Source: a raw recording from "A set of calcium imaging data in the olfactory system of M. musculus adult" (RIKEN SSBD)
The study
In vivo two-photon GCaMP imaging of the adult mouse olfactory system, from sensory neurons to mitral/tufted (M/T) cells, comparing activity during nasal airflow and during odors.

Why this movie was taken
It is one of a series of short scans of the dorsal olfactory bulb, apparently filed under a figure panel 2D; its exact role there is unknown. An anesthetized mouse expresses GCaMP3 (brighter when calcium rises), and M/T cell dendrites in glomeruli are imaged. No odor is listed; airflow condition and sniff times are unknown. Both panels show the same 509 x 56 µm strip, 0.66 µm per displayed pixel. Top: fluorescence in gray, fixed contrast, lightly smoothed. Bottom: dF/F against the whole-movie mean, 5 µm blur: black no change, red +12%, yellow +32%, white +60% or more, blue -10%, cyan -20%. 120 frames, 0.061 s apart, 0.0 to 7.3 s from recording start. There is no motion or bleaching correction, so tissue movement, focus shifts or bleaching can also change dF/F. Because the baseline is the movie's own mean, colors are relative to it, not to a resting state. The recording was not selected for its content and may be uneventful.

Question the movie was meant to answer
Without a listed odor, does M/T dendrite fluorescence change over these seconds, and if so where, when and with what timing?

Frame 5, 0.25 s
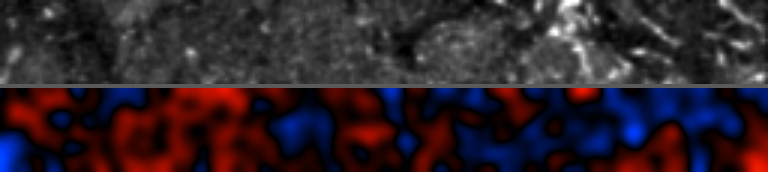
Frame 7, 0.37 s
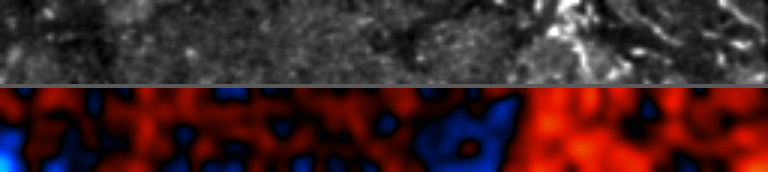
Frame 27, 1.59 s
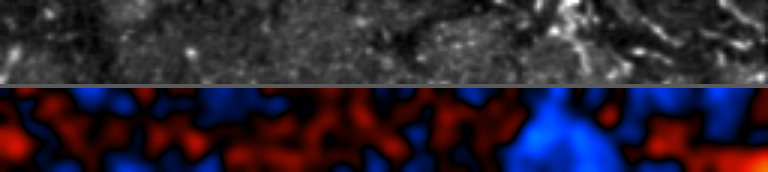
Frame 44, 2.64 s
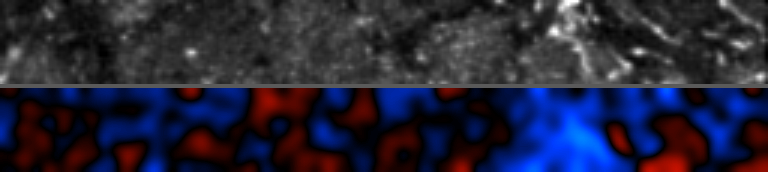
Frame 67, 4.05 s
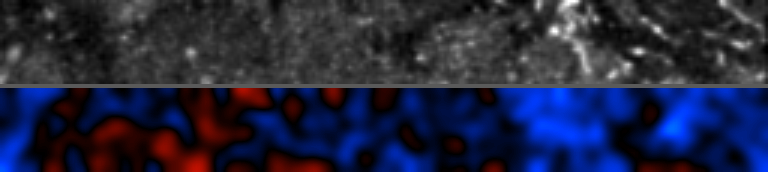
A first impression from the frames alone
The neighbouring tuft skips cycles and changes strength independently. Seen: it misses the strong 0.37 and 0.67 s highs, joins strongly at 1.04 and 1.41 s, exceeds its partner at 3.80 and 5.58 s, and nearly drops out from about 4.4 to 5.1 s. A rigid focus shift should give a more fixed ratio between two adjacent structures. Inference: mechanosensitive input or local inhibition may gate each glomerulus breath by breath. The signal is small, so noise and uneven movement add to the variation.

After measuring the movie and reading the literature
Neighbouring smell units fluctuate differently without odor
In one recording from an anesthetized mouse given no listed odor, one smell-processing unit brightened at every cycle of what is probably the breathing rhythm, while the unit beside it rose strongly on some cycles and hardly at all on 3 to 5 of 20; why is unknown.

What cannot be tested comes first. There is no breathing trace, no blockade of inhibition and no sensory-axon recording, so the proposed gating of each glomerulus is untested. One test also weakens the word "skips": when the neighbour's signal is removed at three time lags, what remains in G1 is no longer locked to the rhythm (p 0.16). That step would also remove a genuine shared response, so it leaves the question open.

What is seen is one adjacent pair over 20 cycles. G2, the trunk-bearing glomerulus, rises at every cycle of a 2.85 Hz rhythm that is probably breathing, with no misses and a coefficient of variation of 0.15. G1 beside it has 0.59 and misses 3 to 5 of 20 cycles. The result holds over five measuring windows and in untouched display values. The moments named by the first reader are mostly right, but the drop-out from 4.4 to 5.1 s contains one clear rise.

The variation in G1 is real signal. Interleaved patches agree at 0.89 after G2 is removed. A fixed ratio to G2 plus noise gives at most 0.25 (99th percentile), and sideways movement predicts 0.04%. The G1-only part fills the outline of G1 and stops at its border with G2, which focus movement would hardly do. The display blur and the whole-movie baseline could not create it: I used the gray panel and every frame. Scattered light from G2 does enter G1 and may supply small G1 responses and part of its locking, although locking survives simple subtraction of that light.

Elsewhere the support is limited. In file 79, 4 of 6 regions, one of them marginally, are irregular and locked, but not beside the steady reference. In file 71 only 1 of 5 is irregular, and it is not locked. The amplitude correlation between G1 and G2 is 0.27 with an interval from -0.17 to 0.61, so independence of size is not established; steady regions also correlate weakly.

The best reading is a weak or near-threshold follower of breathing; ongoing activity with a small breath component is the main rival. The nearest opened paper, PMC7378796, reports odor-free respiration locking as averages; others report ongoing glomerular fluctuations and variable respiratory firing. What is left is one pair followed cycle by cycle: a modest case of a known kind. The source paper was not available.

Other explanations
1) Photon noise: rejected; residual split-half r 0.89.
2) In-plane movement: rejected; 0.04% predicted.
3) Focus movement: about 3%; would have to fill one outline, stop at the border and spare G2; depth cannot be measured.
4) Bleed from G2: present, a G2-locked halo enters G1. It may supply some of G1's small responses and its apparent locking; it cannot make G1-only events or lower G1 amplitude regularity by itself.
5) Undersampling (about 6 frames per cycle): small; G2 sampled identically has CV 0.15, stable over five windows.
6) Slow rhythm near 0.7 Hz: p 0.35, not supported in 7 s.
7) Alternation: lag-1 r -0.30, p 0.20, not supported.
8) Breath depth: should move both glomeruli unless thresholds differ; untestable without airflow. Amplitude against preceding period r 0.24.

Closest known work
Nearest: PMC7378796 (opened): baseline sniff-locking without odor in sensory-axon glomeruli and M/T cells in mice. Same: odor-free breath-related calcium. Differs: inhalation-triggered averages; no cycle-by-cycle comparison of neighbours in the passages read. What is left as new is only one adjacent M/T pair followed cycle by cycle.
PMC8127944 (opened): uses baseline activity correlation to separate M/T glomeruli, so partly independent baselines were assumed; segmented traces correlate less (0.36) than raw ones (0.87), a warning about shared neuropil light.
PMC13116878 (opened): awake glomerular baseline, about 8 Hz ongoing fluctuations, glomerulus as unit; anesthesia usually suppressed it. No per-breath analysis in passages read.
PMC5179112 (opened): three mitral-layer units more variable yet respiration-coupled.
PMC3610170 (opened): in anesthetized mice each inhalation gave an unambiguous response; odor trial variability largely shared across glomeruli. Contrasts with G1.
PMC6597857 (opened): 9.5% of tufted cells respond to clean-air inhalation.
PMC3432043 (opened): no clear match in passages read.

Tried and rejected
Against my reading: lagged regression abolishes G1 locking; wide interval on amplitude correlation; file 71 region R not locked and 4 of 5 regions there not beyond the fixed-ratio limit; file 79 d and main G3 only marginally beyond it (0.40 against 0.36; 0.42 against 0.39), G3 missing 12 of 20 with weak signal; different regions within main also have low amplitude correlations although steady (0.25 for G2 and dendrites), so a low correlation alone does not show independence. My first report said the mix repeats in both other movies; that was too wide.
Also tried: quadrant and patch splits, motion and region regressors; ICA, giving G1 and G2 as separate components; fixed-ratio simulation, bleed subtraction, 0.7 Hz null; alternation; five windows and untouched display values. An all-or-none reading: the raw amplitude gap (9.0 to 13.4%) closes after bleed subtraction, so not claimed. A check failed; searches ran out.

